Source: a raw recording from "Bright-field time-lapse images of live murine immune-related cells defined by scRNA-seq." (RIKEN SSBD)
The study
The depositors filmed single live mouse cells without labels, then isolated each with an automated cell picker and assigned its type by single-cell RNA sequencing. One set covers three cell lines (T cell, leukemia, hematopoietic progenitor); the other covers primary peripheral blood mononuclear cells (CD4+ T, CD8+ T and B cells).

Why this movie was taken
It is one of many recordings in the blood cell set, pairing a cell's appearance over time with its sequenced type; it was not chosen for an event. The cell was typed as a CD8+ T cell. Greyscale bright field, one focal plane, Nikon Ti2-E, 20x objective; brightness is optical contrast and depends on focus, not a reporter. 30 frames, 1 min apart, 0 to 29 min. The field is a 32 x 32 µm crop, enlarged 4x (0.08 µm per pixel as shown; original 0.32 µm), with fixed contrast and no frames dropped or averaged. The crop appears re-centred on the cell in each frame (inferred), so travel cannot be read and neighbours or debris may shift. Anything else in view is unidentified. No treatment, stimulus or control is recorded; medium, temperature and substrate are unknown.

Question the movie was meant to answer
What do this cell's outline, surface and internal texture look like over 29 min, and do they change?

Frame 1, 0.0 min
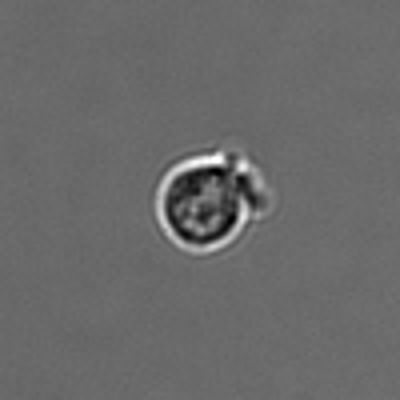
This CD8+ T cell is a circulating lymphocyte, a cytotoxic precursor that patrols blood and lymphoid tissue until its receptor meets peptide on MHC class I. In such cells a large nucleus fills most of the volume, leaving a thin rim of cytoplasm with a few mitochondria. Beneath the membrane, a cortex of actin and myosin, tied on by ERM proteins, sets the shape: even tension keeps the cell round, while local actin assembly or weakened attachment lets a lamellipodium or bleb push out. The recording asks how outline, surface and internal texture behave over half an hour with no recorded stimulus.

At the start the cell is compact, about 6 to 7 µm across, the size of a resting rather than a blasting lymphocyte. Most of its edge is smooth and sharply bounded, suggesting an intact membrane under even tension. The mottled interior probably combines clumped nuclear chromatin with overlying organelles, which cannot be separated without a label.

Symmetry is broken on one flank, where a lobe about 4 µm long lies against the body and the rim is interrupted at its base. This may be a protrusion or uropod-like tail, a bleb, or an attached fragment such as a platelet; whether it remodels with the cell should help decide.

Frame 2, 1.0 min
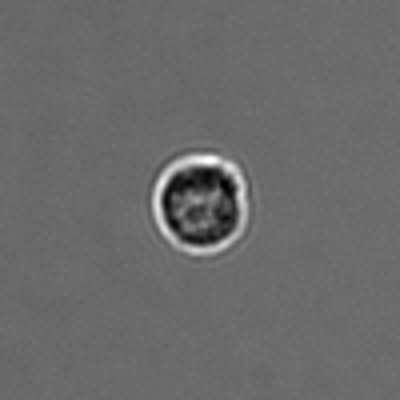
The T cell has lost its side lobe within one minute and is now almost round, with a continuous rim where the edge was interrupted. The most likely reading is that the cell pulled in a protrusion of its own: a low shoulder and a shallow notch remain on that same flank, and no loose fragment lies nearby. In other cells, a bleb is drawn back over about 1 to 2 min as the re-formed cortex contracts, probably through myosin (PMC4632591), and in Arp3-depleted CD8+ effector T cells in about half a minute; unperturbed cells of that kind made lamellipodia and no blebs (PMC7028084). Either a ruffle or a bleb therefore fits. A platelet or debris that detached and drifted out of the crop, or the cell tipping to hide the lobe, remains possible.

The body has not visibly swollen, but so thin a lobe would add only a few percent of volume. The internal mottling largely keeps its pattern, turned by about 30 degrees, so the cell or its contents probably rotated modestly in the plane; so small a turn would not hide the lobe. The smooth, closed outline argues against membrane rupture.

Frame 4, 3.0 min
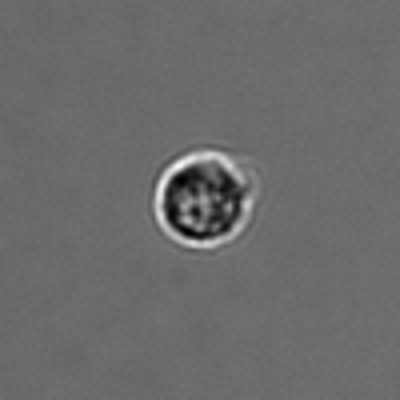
The T cell is protruding again. By 3 min a thin, faint lobe, reaching about 1 to 2 µm out, has formed on the same flank that lost one earlier. At 2 min the cell was still nearly round, with only a shoulder and a gap in the rim on that side, so most of this growth took a minute or less. Its return weakens the idea of a detached platelet and favours the cell's own cycle of extension and withdrawal, although a rolling cell with a persistent lobe could look similar.

The lobe lacks the body's mottling, so it probably holds little more than cytosol. The body's edge stays visible and flattened beneath it, as when membrane lifts off the old cortex in a bleb, but a thin actin-driven lamella seen edge-on or out of focus would also fit. Repeated activity on one side suggests a locally weak cortex or incipient polarity. The rest of the outline holds its shape.

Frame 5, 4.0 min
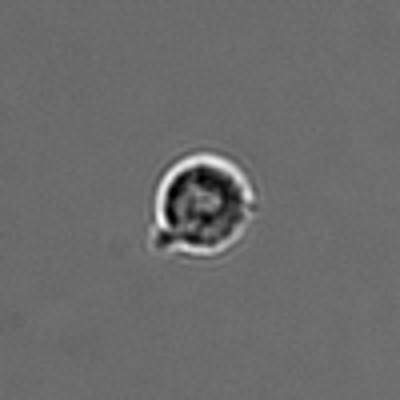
The T cell has withdrawn its faint lobe and now bears a stubby projection on nearly the opposite side, so a new site has become active. Only a tiny nub and a rim gap remain near the old site, while the new knob reaches about 1.5 to 2 µm out. Both changes fit within a minute, fast enough for pressure-driven blebbing or actin-driven extension.

The knob is dark where the lobe was pale, and dark material runs through the broken rim into the body. It may be thicker, or cytoplasm and perhaps organelles may have entered it, as in a short uropod; focus could also darken it, and an attached particle is not excluded.

The earlier suggestion of one persistently weak flank is weakened, because the cell can also protrude far from it. Rotation alone explains this poorly. The mottling, now a dark arc around a paler centre, loosely matches the previous minute's turned by about 35 degrees, which would carry the lobe's site only as far as the nub, not halfway round to the knob. Tipping out of the plane could still have brought a hidden projection into view.

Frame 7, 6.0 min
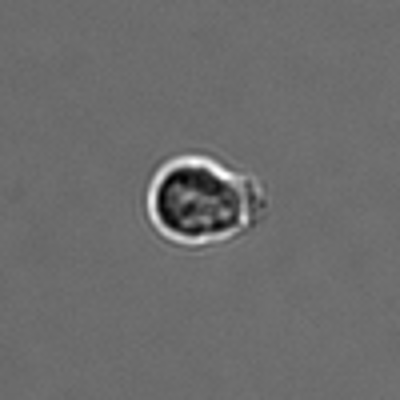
The T cell is now deforming its whole body, not just its edge. By 5 min it had lost the dark knob and, still nearly round, carried a low cap with a dark base at a new site, while the rim roughly opposite was broken over a second, pale bulge. By 6 min both were gone and the body had become pear-shaped, tapering toward a broad, thin lobe about 4 µm wide and 1.5 to 2 µm long. One flank beside the lobe is concave, suggesting that actomyosin tension is pulling the cortex in there while the opposite pole stays round.

The body's mottled contents stop at a nearly straight border, leaving the lobe thin. Its uneven, speckled texture suggests a folded or ruffling actin-rich lamella more than a smooth, pressure-filled bleb, though small organelles could add specks.

The knob's loss within a minute argues against a stable uropod. The mottling at 5 min matched that at 4 min turned by only about 15 degrees, so in-plane rotation did not carry the knob to the cap's site, and rigid rotation explains so many changes of form poorly. The pear shape may be the start of polarisation; without readable travel, front and rear cannot be assigned.

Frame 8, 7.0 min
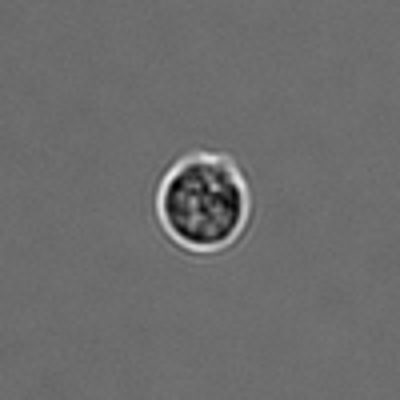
The T cell has rounded up again within a minute, reversing the deformation of its whole body. The taper, the concave flank and the speckled lobe are gone, and the body is now nearly circular, about 6 µm across inside the rim. The simplest explanation is that the lobe's actin came apart or was pulled in, and that cortical tension evened out and drew the cell back toward a sphere. An end-on view of the pear could also look round, but the body is slightly wider than the pear's short axis was, which mildly favours real rounding.

This weakens my suggestion that polarisation was starting: the asymmetry did not last. Only a low cap, about half a micrometre high, remains, roughly a quarter turn from the lobe's site. It sits close to where the 5 min cap stood, so renewed activity at that site is at least as likely as the lobe's remnant being carried round by rotation.

The mottling now spreads more evenly through the body, probably because its nucleus and organelles relaxed with the shape, although rotation or focus could contribute.

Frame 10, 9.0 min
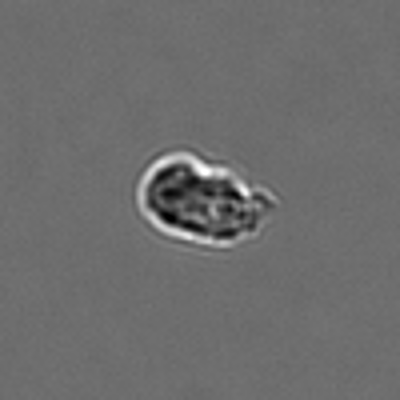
The T cell has elongated along one axis, so the tendency to polarise that I doubted at 7 min has returned more strongly. At 8 min the body was still round, but it carried a faint lobe with a dark spot near the earlier cap and a second thin fringe about a quarter turn away. Within the next minute, the whole body stretched to about 9 to 10 µm, plus a pointed, ragged tip about 2 µm long on the fringe's side. The speckled lobe at 6 min stood on this side too, so the cell may be reusing a primed stretch of cortex.

Actin assembly probably drives the ragged end, where the rim is broken and folded, while actomyosin tension keeps the opposite pole smooth and indents one flank. Mottled material now fills both halves, so the nucleus has probably deformed or shifted along with the cytoplasm. A one-sided notch formed this quickly argues against division.

Crawling T cells often have a ruffling front and a smoother body, but without readable travel the ragged end is only probably the front. Tumbling could expose a hidden long axis, though the new notch favours real deformation.

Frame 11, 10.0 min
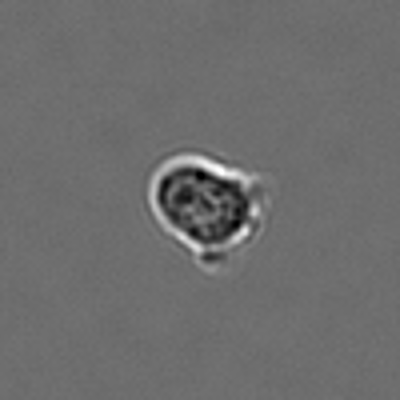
The T cell has partly drawn its elongated body back in, within a minute, without fully losing its axis. The body has shortened from about 9 to 10 µm to roughly 8 µm, and the notch has opened into a shallow, flattened flank. Cortical tension has probably evened out as the ragged tip was pulled in or its actin came apart. A mostly continuous rim now separates the mottled contents from that end, leaving a thin fringe about 1 µm wide, so nucleus and organelles probably recoiled with the body.

About a quarter turn away, the cell carries a new lobe about 1.5 µm long with a dark spot at its base, which could be trapped cytoplasm, a fold or an attached particle. Because the smooth pole and the indented flank keep their places, large in-plane rotation is unlikely; this looks like a new protrusion site. Competing protrusions resemble the pair at 8 min and suggest that polarity is present but unstable.

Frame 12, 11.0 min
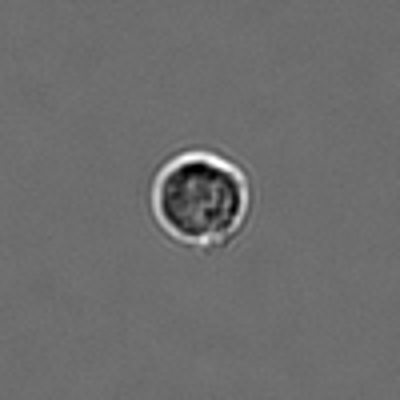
The T cell has completed the recoil that began at 10 min, returning to a nearly round body about 6 µm across inside the rim. The fringe at the former ragged end and most of the neighbouring lobe have gone within a minute. Cortical actomyosin probably drew the remaining elongation in as the protrusions' actin came apart. The smaller profile need not mean lost volume, because a short ellipsoid rounding into a sphere would shrink in projection too.

The cell keeps traces of both earlier features. The indented flank survives as a slight flattening, and a rim gap with a tiny stub marks roughly where the lobe stood. Their retained places make large in-plane rotation unlikely, although tipping out of the plane could still add to the rounding. The lobe's dark spot has vanished with it, which favours a fold or trapped cytoplasm over an attached particle, unless one detached.

This repeats the recovery at 7 min: the cell breaks symmetry but does not yet stabilise a front.

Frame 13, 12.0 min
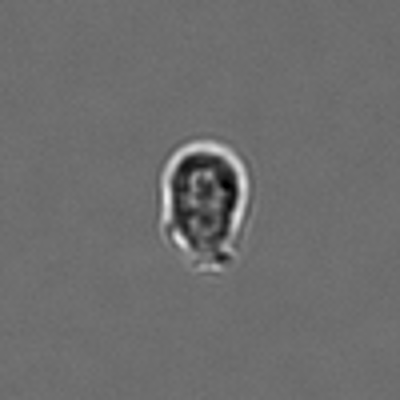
The T cell has broken symmetry again within a minute, this time elongating toward the rim gap and stub left by the lobe that appeared at 10 min. The body has narrowed from about 6 to 5 µm while lengthening to 7 or 8 µm, and a thin lobe adds another 1.5 µm. Narrowing with lengthening suggests that cortical actomyosin squeezes the sides while actin assembly or pressure pushes out at a weakened spot; swelling fits less well.

If the cell has not rotated, its axis has swung about a quarter turn from the one at 9 min, as though the rival lobe had won. A remnant site may therefore prime the next protrusion, for instance through leftover actin or a poorly reattached cortex.

The opposite pole has rounded out, erasing the flattened flank, and the mottled contents taper toward the lobe, so the nucleus has probably deformed too. A dark spot has returned at the lobe's base, so its earlier loss no longer argues strongly against an attached particle, although a recurring fold also fits.

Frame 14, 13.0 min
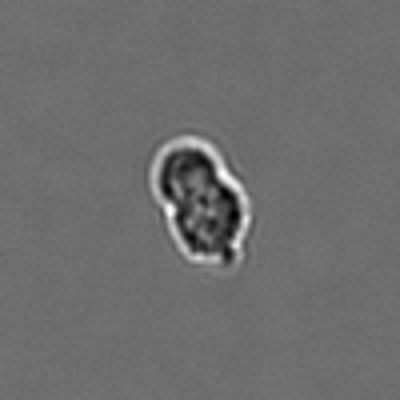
The T cell keeps its new axis, tilted slightly, and lengthens further while developing a waist; earlier elongations had begun to shorten by the next minute. The body is now about 9 µm long inside the rim, with both flanks indented to leave a neck of roughly 3 to 4 µm. Mottled contents run through the neck and fill the end that carried the thin lobe, while the smooth opposite pole has narrowed. Cortical actomyosin is probably squeezing cytoplasm, and perhaps the nucleus, toward that end.

Migrating T cells typically have a rounded main body holding the nucleus, then a narrowing zone and a trailing uropod about 3 to 5 µm long (PMC2276041). By that comparison the larger, filled end would be the front and the narrowed pole the rear, but travel is unreadable. Early cytokinesis looks unlikely: the neck is offset and broad, in a cell of resting size.

The dark spot remains near the filled end, now in a rim gap and apparently continuous with the body, which favours a small cytoplasm-filled knob over an attached particle.

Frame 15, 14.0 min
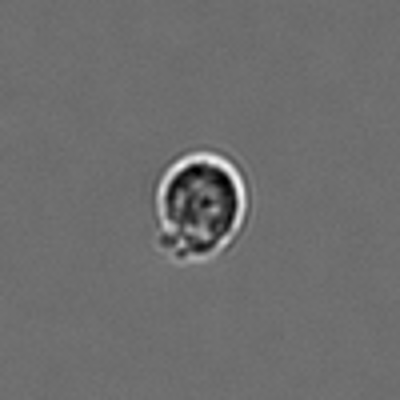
The T cell has released its waist and recoiled within a minute, so this longer elongation also failed to become a stable polarised shape. The body has shortened from about 9 µm to roughly 7 by 5.5 µm inside the rim, and both indentations are gone. Actomyosin tension at the neck probably relaxed or spread around the cortex, letting nucleus and cytoplasm round up together. A nucleus finishing passage through a constriction could look similar, but the loss of the neck further weakens cytokinesis.

The cell now bears two dark knobs, each about 1 µm across, beside a rim gap on one flank. They lie about a sixth of a turn from the single knob at 13 min, so that one may have split, been carried round by rotation, or been replaced. A thin dark strand seems to join them to the body, favouring folded membrane or small cytoplasm-filled blebs, though attached particles remain possible. The otherwise smooth body shows no widespread blebbing suggestive of apoptosis.

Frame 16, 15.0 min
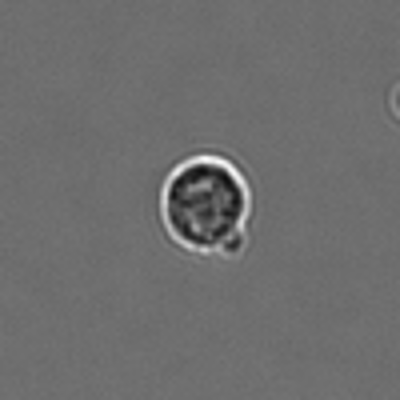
The T cell has finished recoiling from its 13 min elongation, rounding from about 7 by 5.5 µm to 6.4 by 6 µm inside the rim. Cortical actomyosin tension has probably evened out again, and the smooth outline still gives no sign of widespread blebbing.

In place of the paired knobs, the cell carries a single dark one about 1.5 µm across, roughly a fifth of a turn away, and the rim has closed where the pair stood. It stands where the 13 min knob did, close to the dark spot at 12 min and the stub at 11 min. One site may therefore have stayed primed while the pair formed and withdrew elsewhere, or the cell may have rocked away and back.

The outline bends outward to meet the knob, favouring membrane continuity, although a pale band at its base leaves an attached particle possible. Repeated dark knobs since 12 min, despite large changes in body shape, make a lasting structure, perhaps a small uropod-like tail, more plausible than at 6 min. The rounded object newly at the crop edge is not touching the cell.

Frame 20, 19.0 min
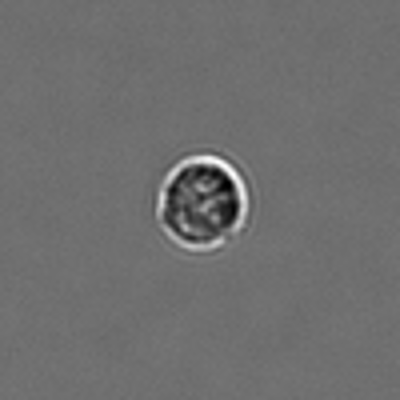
The T cell has entered its calmest spell so far: for four minutes it stays nearly round, about 6 µm across inside the rim, without stretching its body. Cortical tension is probably winning over protrusive force, although energy supply, temperature and adhesion could also matter and are unknown.

The cortex is still active. The dark knob was gone by 16 min, leaving a closed rim; a low, broken fringe lifted on one side at 17 min, then a faint cap on the opposite side at 18 min, each well under 1 µm high. By 19 min both have subsided, leaving a slight corner and a rim gap near the old knob's site, with dark contents reaching into it. These look like small ruffles or aborted blebs, or one site carried round by rotation.

The knob's loss weakens my 15 min suggestion of a lasting uropod-like tail, unless it tipped above or below the body. The mottling rearranges each minute, so organelles are moving, the cell is turning, or focus is shifting.

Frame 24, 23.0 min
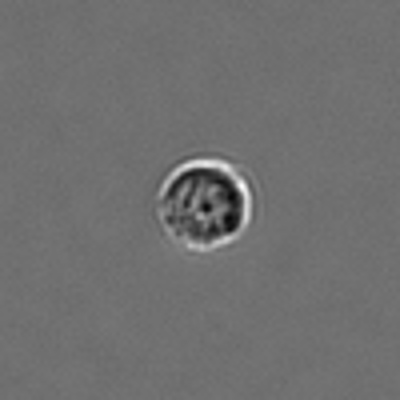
The T cell stays nearly round, about 6 µm across inside the rim, but its cortex becomes active again, so the calm spell extends to body shape only. By 20 min the rim gap had closed. At 21 min a blunt corner pushed out near that site, enclosing a pale oval about 1.5 µm long. A minute later a ragged, broken fringe about 4 µm wide and 1 µm high, with a dark spot near the corner's site, spanned that flank.

By 23 min the cell has mostly withdrawn it, leaving a faint, speckled edge beside it and a shallow notch with a faint cap elsewhere. Actin-driven ruffling probably explains the ragged fringe better than one smooth bleb. The oval may be a ruffle or bleb overlapping the body, or a transient vacuole. The retained size and contents argue against rupture; the faint edge could be thin or tilted out of focus.

A dark central spot is present at both 22 and 23 min, possibly an organelle or chromatin clump. The mottling around it does not keep its pattern, even allowing for a turn, so the spot says little about whether the cell tumbled.

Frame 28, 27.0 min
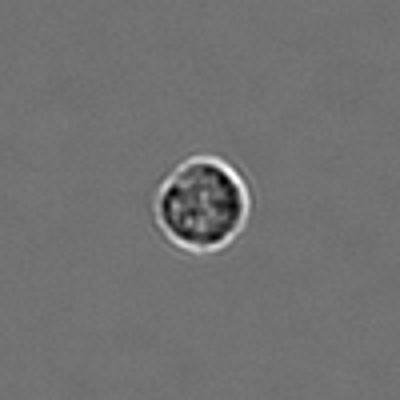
The T cell holds its rounded state. It has now gone about 12 minutes without stretching its body, and its surface activity shrinks to small, brief protrusions along one flank. By 24 min the faint, speckled edge had become a mostly continuous rim with a slight shoulder. At 25 min a dark nub under 1 µm wide stood at a rim break near that shoulder, and beside it a thin, pale fringe reached about half a micrometre beyond the rest of the edge. A minute later the nub was gone and the fringe had shrunk to an uneven, broken edge. A small bleb and a low lamella or ruffle fit, although a passing particle could mimic the nub.

By 27 min the rim is closed all round, with only a flattened flank and blunt corners. The cortex has probably reattached and evened its tension while actin assembly stays weak or scattered. Lower energy supply, cooling or poor adhesion could also quieten it. The steady width of about 6 µm inside the rim and the retained mottling argue against swelling or lysis.

The dark central spot was lost by 24 min. The mottling still rearranges each minute, leaving organelle motion, rotation and focus unresolved.

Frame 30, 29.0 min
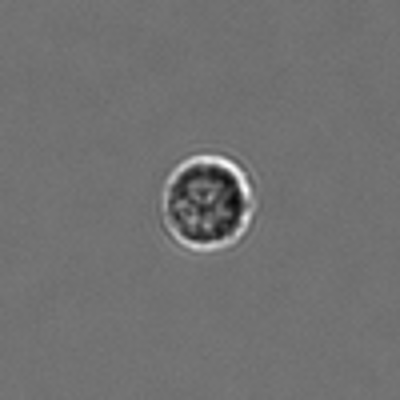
The T cell ends the recording still rounded, about 6 µm across inside the rim, now 14 minutes without stretching its body. The flattened flank seen at 27 min kept a thin, uneven edge at 28 min and had rounded out by 29 min, probably as cortical tension evened out. On roughly the opposite side, where the rim was closed a minute earlier, a gap has opened with a nub under half a micrometre high. Dark contents lie just beneath it, so a tiny bleb or starting ruffle fits, though a small particle could look similar.

The interior changes from a dark patch along one side to a darker periphery around a pale, branching centre, perhaps clumped chromatin, but focus or rotation could produce this.

Over 29 minutes, repeated failed attempts to polarise gave way to quiet rounding with small surface activity. The intact outline and steady size argue against lysis, but cannot show whether the cell is resting or losing motility in these unrecorded conditions.

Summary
This CD8+ T cell's shape probably reflects a contest between protrusion, driven by actin assembly or pressure, and actomyosin tension in a cortex that pulls it back toward a sphere. From 0 to 4 min the cell extended and withdrew lobes and a knob within about a minute each, while its body stayed nearly round. It then deformed as a whole: it became pear-shaped at 6 min, stretched to 9–10 µm at 9 min, and elongated along another axis at 12 min, forming a waist at 13 min. Each time it recoiled, becoming round by 7, 11 and 15 min. Mottled contents filled both halves of the elongated shapes, so the nucleus probably deformed or shifted too. After 15 min the body stayed about 6 µm across inside the rim, with only small caps, fringes and nubs, the largest at 22 min. The cell repeatedly broke symmetry without stabilising a front, then quietened. Its protrusions often returned to the same stretch of edge. Its intact outline and steady size argue against lysis.

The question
The movie answers this partly. The outline is clear: this is a small, round cell that can deform reversibly within a minute or two, as at 6, 9 and 13 min against 7, 11 and 15 min, then stays round to 29 min. The surface is mostly smooth, but protrusions recur: a side lobe at 0 min, a speckled lobe at 6, a dark knob at 15, a ragged fringe at 22 and a tiny nub at 29. The internal texture is mottled throughout. From 0 to 1 and 4 to 5 min its pattern largely persisted with a small turn; later it rearranged nearly every minute, and one unlabelled focal plane cannot separate organelle or chromatin movement from tumbling or focus. Travel is unreadable, and one cell cannot define the CD8+ type: of three other CD8+ cells filmed the same way, one alternated between round and strongly elongated until at least 25 min, one stayed near round and one hardly changed.

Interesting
1. The cell stretched repeatedly until 13 min, then stayed round from 15 min. It may have lost adhesion, energy supply or responsiveness, or simply paused; among resting human CD4+ T cells in collagen, many show only temporary activity or stay round (PMC2276041). The change is clear, its cause unknown. Longer films at controlled temperature, with and without ICAM-1 or chemokine, plus calcium and viability dyes, would test this.

2. Protrusion sites were reused. The side with the 6 min lobe bore the fringe at 8 min and the ragged end at 9 min. The site of the 11 min stub lay near the 12 min elongation and the knobs at 13 and 15 min, the rim gap at 19 and a dark spot at 22. From 11 to 22 min the rim was weakest within 20 degrees of this site in 6 of 12 frames, where chance predicts about one. A withdrawn protrusion may leave actin or a weak cortex that primes the next. Confidence is low to moderate: the site was chosen after viewing, and rotation is possible. Imaging F-actin and membrane every few seconds in 3D, then comparing site reuse with chance, would test it.

3. Dark knobs recurred from 12 to 15 min, were paired at 14 min and were gone by 16 min, though a dark spot returned near the same site at 22 min. They may be cytoplasm-filled blebs, a transient uropod or an attached platelet. I moderately favour cell membrane, because the outline bends to meet the knob at 15 min. Membrane dye, phospho-ERM and CD41 staining would separate these; myosin inhibition would test contractility.

